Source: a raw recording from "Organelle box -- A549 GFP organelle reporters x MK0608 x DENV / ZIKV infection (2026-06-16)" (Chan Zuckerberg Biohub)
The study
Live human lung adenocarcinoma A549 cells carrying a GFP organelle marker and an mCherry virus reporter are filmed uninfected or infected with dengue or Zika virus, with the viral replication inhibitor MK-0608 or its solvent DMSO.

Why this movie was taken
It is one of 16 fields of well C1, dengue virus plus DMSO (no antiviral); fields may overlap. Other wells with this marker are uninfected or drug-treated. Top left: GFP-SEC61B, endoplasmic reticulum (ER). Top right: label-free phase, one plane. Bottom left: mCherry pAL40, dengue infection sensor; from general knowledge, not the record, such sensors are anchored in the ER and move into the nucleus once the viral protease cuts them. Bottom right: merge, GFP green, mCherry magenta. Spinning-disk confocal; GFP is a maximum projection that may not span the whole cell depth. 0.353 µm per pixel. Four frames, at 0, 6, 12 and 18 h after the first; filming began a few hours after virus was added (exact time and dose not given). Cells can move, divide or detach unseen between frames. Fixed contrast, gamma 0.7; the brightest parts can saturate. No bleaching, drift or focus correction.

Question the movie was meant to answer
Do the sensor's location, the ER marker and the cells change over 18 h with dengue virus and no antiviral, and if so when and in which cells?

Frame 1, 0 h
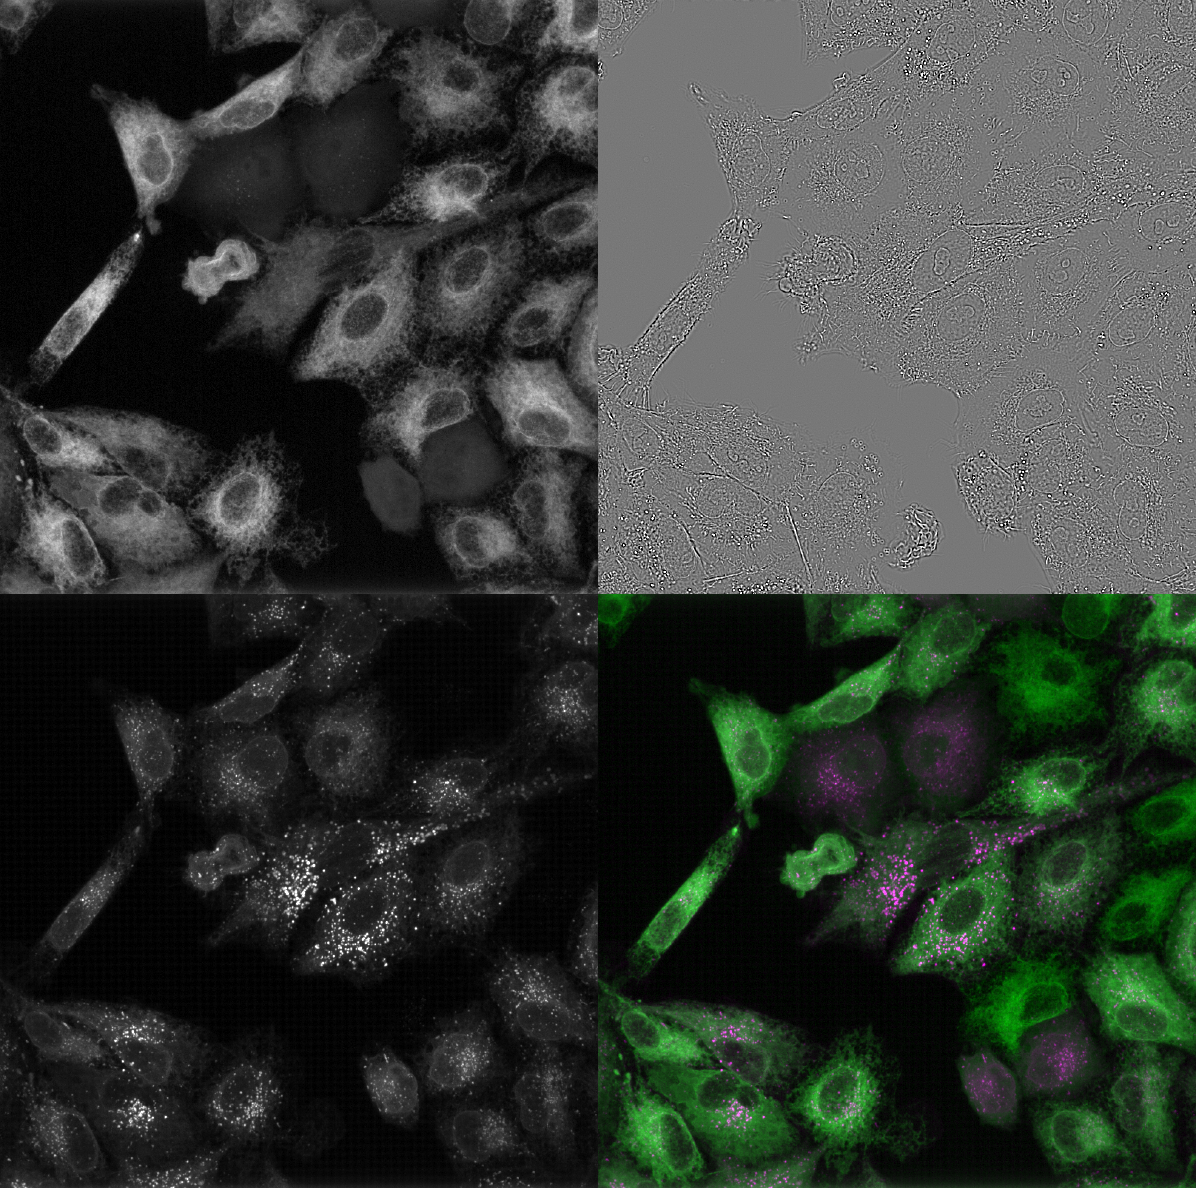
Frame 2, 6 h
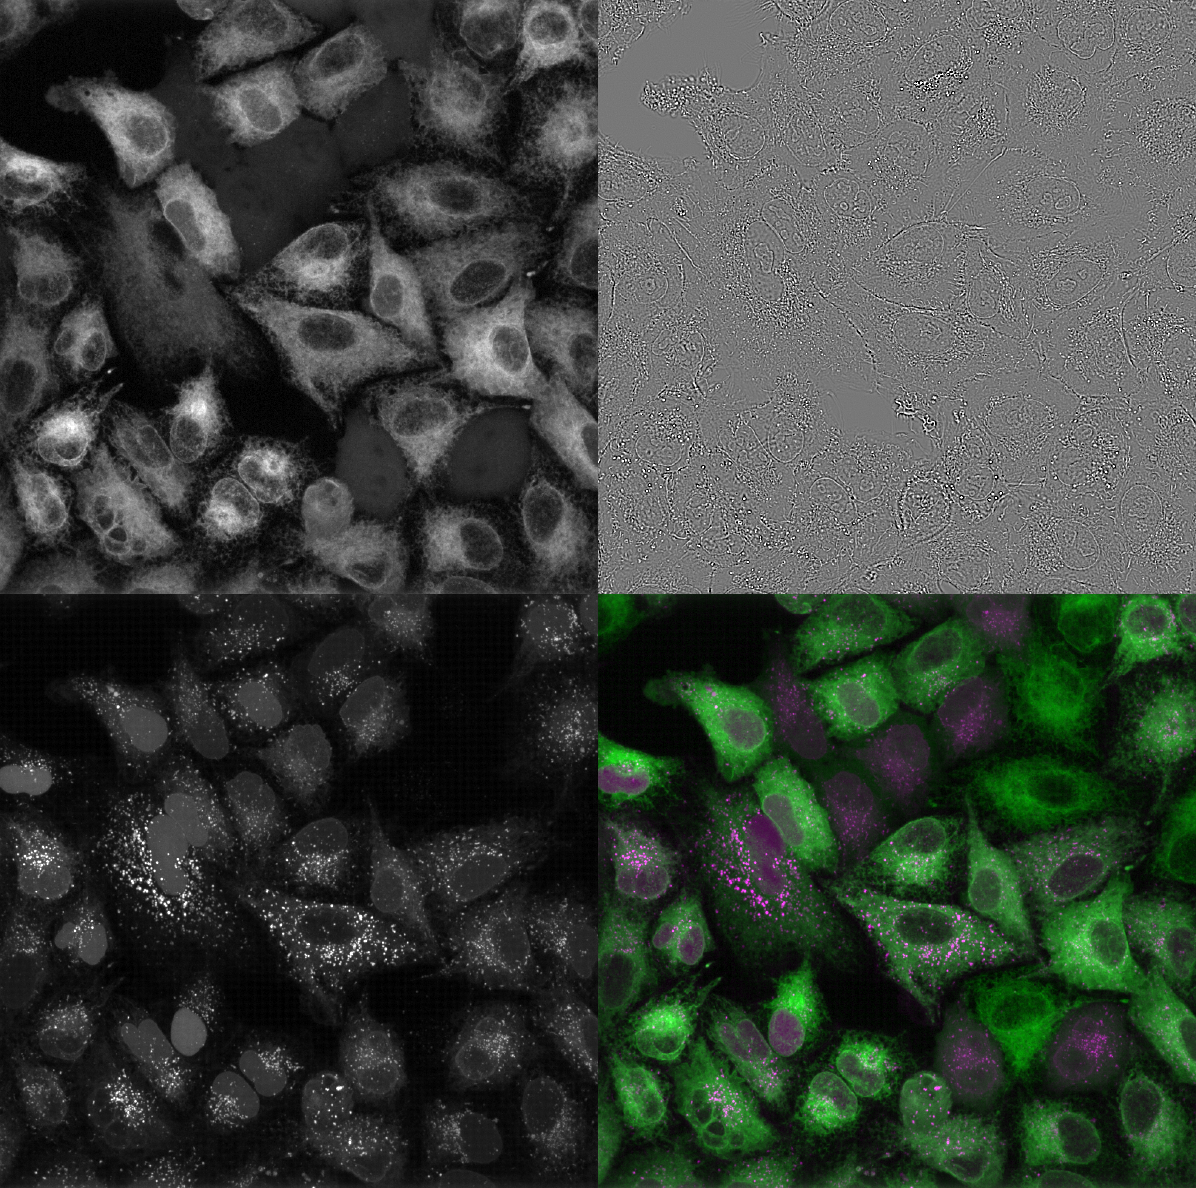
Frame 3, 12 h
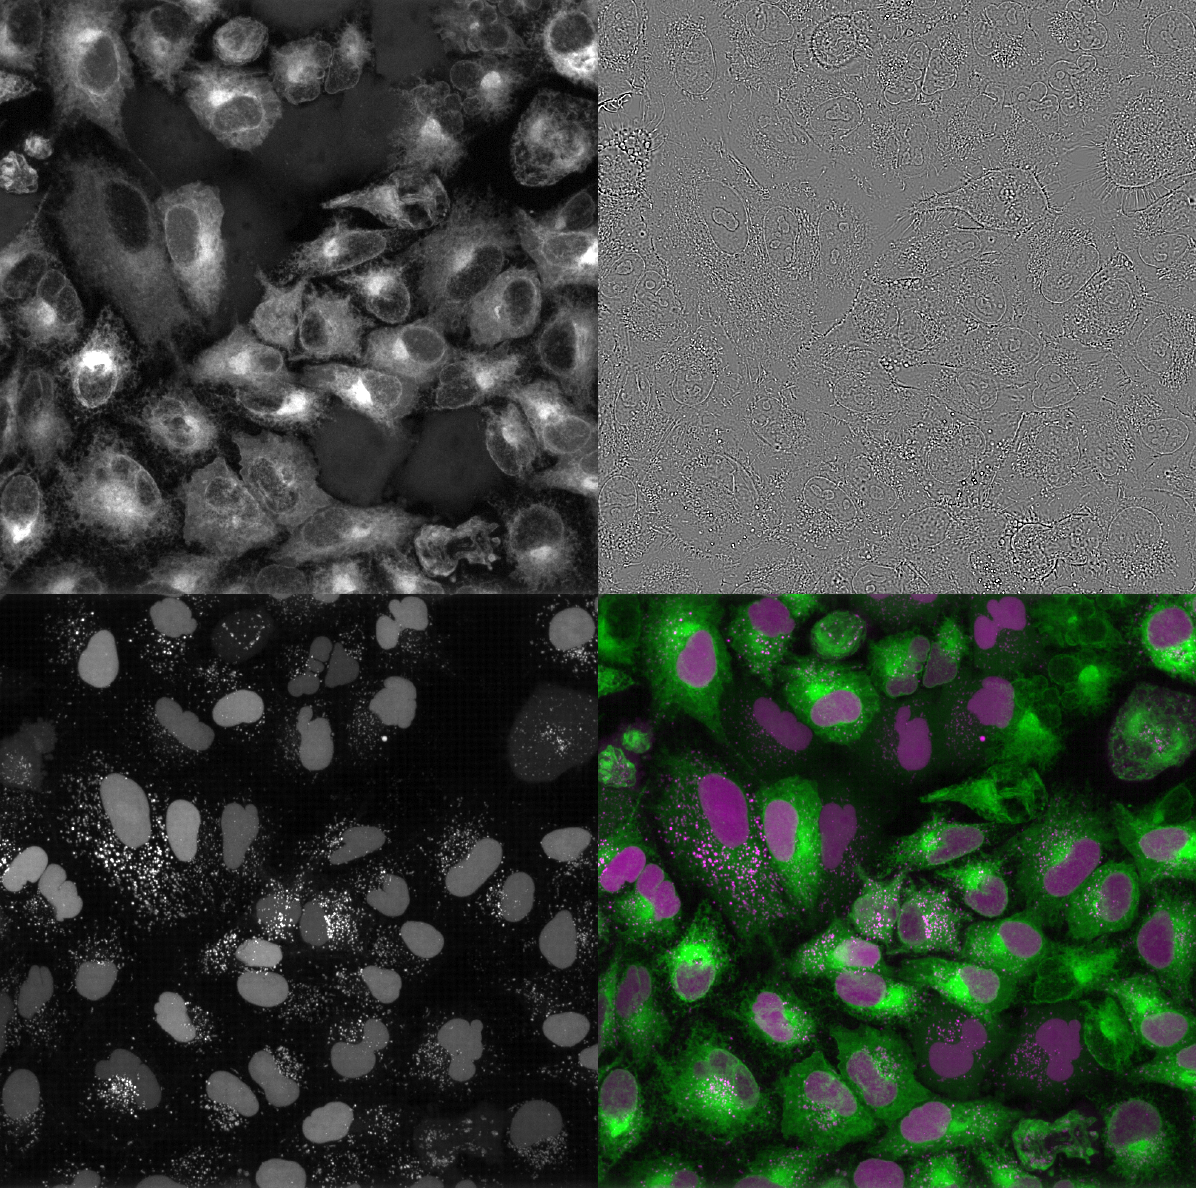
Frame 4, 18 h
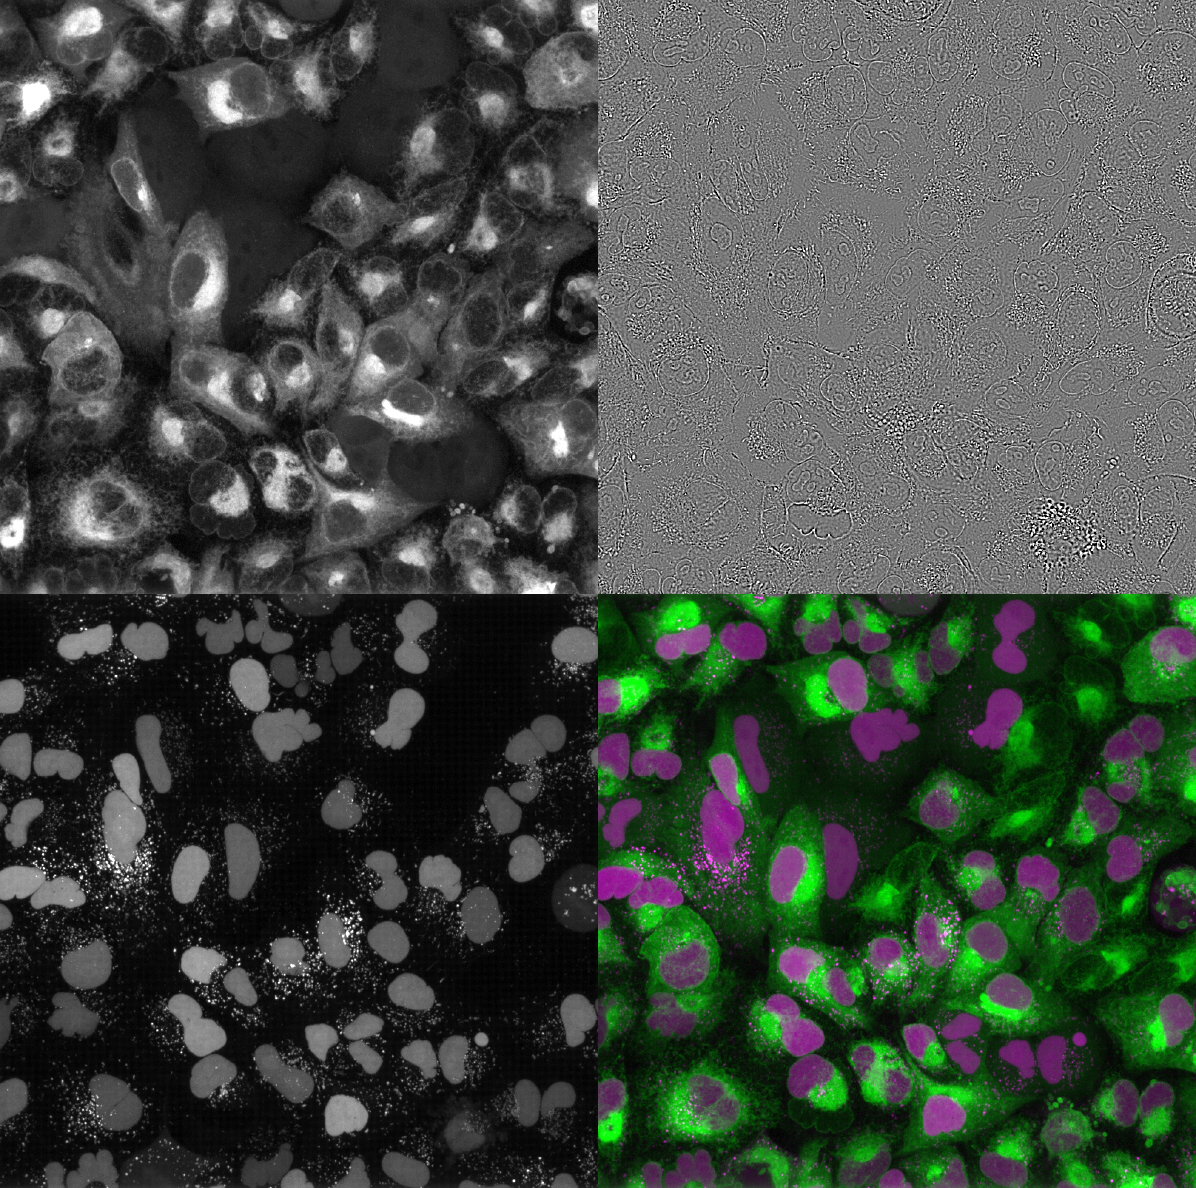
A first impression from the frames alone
SEC61B-dim cells progress from smooth nuclei to budded, lobed or split nuclei. Seen: SEC61B-dim cells in these areas have mostly round or oval nuclei at 0 and 6 h. They have notched or bilobed nuclei at 12 h. At 18 h one is flower-like with several buds and others are split into pieces. No dense ER mass is visible against them, although their low marker level could hide one. Inference: the distortion may grow over the infection without marker overexpression. Possible causes are unlabelled viral membrane, juxtanuclear microtubule or actin forces, lamina weakening, or mitotic slippage. Caveats: uninfected and MK-0608 fields also contain lobed nuclei, and outlines are harder to judge before the nuclei fill.

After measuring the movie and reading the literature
Lobed nuclei in one dengue-infected field
In one field of dengue-infected lung cells, six of eight cells lacking the green ER label had lobed or split nuclei at 18 hours, but some were irregular before, two looked smooth again, none of six such cells in two sister fields was strongly lobed, and lobed nuclei also occur without virus.

What could not be tested comes first. Uninfected unlabelled cells are too few to compare, filming is six-hourly, and there is no DNA, lamin, tubulin or viral marker. So whether infection causes the lobing is open.

The 'SEC61B-dim' cells are best read as unlabelled: their GFP is a haze without ER network, while they carry the sensor. In this field all 7 readable unlabelled cells have irregular nuclei at 12 h, and 6 of 8 are lobed or split at 18 h, including a flower, an hourglass and a pair in two pieces each. By solidity the 12 h effect is milder: 4 of 7 below 0.93, against 4 of 22 other filled nuclei.

The smooth-then-lobed story is only partly right. The lower-right pair is indented at 0 h and double-outlined at 6 h. A top-centre nucleus is scalloped at 6 h. Two others look smoother at 18 h than at 12 h. Identities are by position, and projection or rotation could contribute to apparent splitting or smoothing.

It does not repeat strongly. In C1_9, 0 of 4 unlabelled nuclei are lobed at 18 h although filled with sensor; in C1_12, 2 of 2 are only mildly indented. The drug-treated infected field has 1 bilobed of 4 measured. Uninfected labelled cells show notched, lobed and double nuclei, at least 5 and 7 in the two fields by unblinded eye. Filled nuclei at 18 h do not differ between DMSO and MK-0608 (0.939 versus 0.937, p=0.65; 19/36 versus 8/24, p=0.19), but the drug-well nuclei are breakthrough-infected and the sample is small.

My favoured account (about 50%) is ordinary A549 irregularity deepened in some cells by virus-gathered ER. Labelled neighbours bend round bright ER. The direct check was weak: sensor puncta face the deepest concavity in 7 of 12 nuclei, near what chance allows, only 2 of 5 at 18 h, and not in the hourglass. Baseline variability alone (35%) is therefore a close rival; division remains possible for the split pair.

No paper accompanies the record. Bean-shaped nuclei beside the viroplasm are published for Zika, with similar dengue viroplasms (PMC8699624). What remains is that extreme lobing can occur in cells with no visible SEC61B-GFP, in one field. Dense filming with DNA and viral markers, beside uninfected unlabelled cells, would decide the cause.

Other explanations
1. Baseline A549 variability alone, made conspicuous when the sensor fills nuclei, about 35%. For: uninfected lobed nuclei, early lobes, two nuclei becoming smooth, no repeat in C1_9, and no DMSO excess over MK-0608 among filled nuclei at 18 h (median solidity 0.939, n=90, versus 0.937, n=26, p=0.65; shuffled scoring 19/36 versus 8/24, p=0.19; strict score 11/36 versus 5/24, p=0.55). Against: conspicuous change in several top-centre cells. The drug-well nuclei are themselves breakthrough-infected, so this is not an uninfected test.
2. Normal, failed or abnormal division, about 10% as the main cause, higher for the lower-right pair. For: two pieces and a faint boundary, double nuclei in controls. Against: lobes preceded the split.
3. Lamina weakening, cytoskeletal force or early apoptosis, about 5%. Untested; cells remain spread and nuclear sensor is even.
4. Projection or overlap: see tried_and_rejected. It could produce touching 'pieces' or apparent rejoining, not the deep open notches.

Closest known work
PMC8699624 (opened in passages), the nearest: Zika gathers ER into one juxtanuclear viroplasm and the nucleus is 'typically distorted into a concave bean-like shape' beside it; dengue serotype 2 forms similar toroidal viroplasms, more slowly. The Figure 1 caption suggests it shows this. Same: flavivirus, compact juxtanuclear ER, nuclear concavity. Differs: SNB19 cells in the captions read, nuclear shape stated for Zika, beans rather than flower, hourglass or split forms, no ER-marker-negative cells. Left as new: those more extreme shapes, and their presence in marker-negative cells, in one field. PMC10754076 (opened in passages): live Zika perinuclear ER compartments; passages read do not mention lobed nuclei. PMC9640912 (opened in passages): same reporter principle with dengue; passages read do not mention lobing. PMC7354628 (abstract only): dengue/Zika protease alters nucleoporins; not shape.

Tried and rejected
Display and projection: GFP is a maximum projection and how the mCherry panel was projected is not stated, so overlapping or tilted lobes can merge, separate or look smooth, and apparent reversal or splitting between frames could come from rotation. Deep open notches and buds cannot come from averaging. Six-hour sampling cannot exclude cell swaps or a missed mitosis. Failed: GFP-dark seeds for early and uninfected nuclei landed mostly in gaps, so uninfected frequency is unmeasured. Solidity by GFP texture gave 1-5 unlabelled nuclei per field and missed two here. A low-texture C1_12 object at 493,456 (0.96) was not verified as unlabelled and is not counted. A check crashed at saving; only its overlays were drawn. Shuffled scoring had one scorer, included merged nuclei, and some crops were recognisable. In the puncta-angle test the flower was dropped as merged with its neighbour, and the two split pairs because the gap is not a concavity; with all 15 objects and the same 60-degree limit it is 9 of 15.

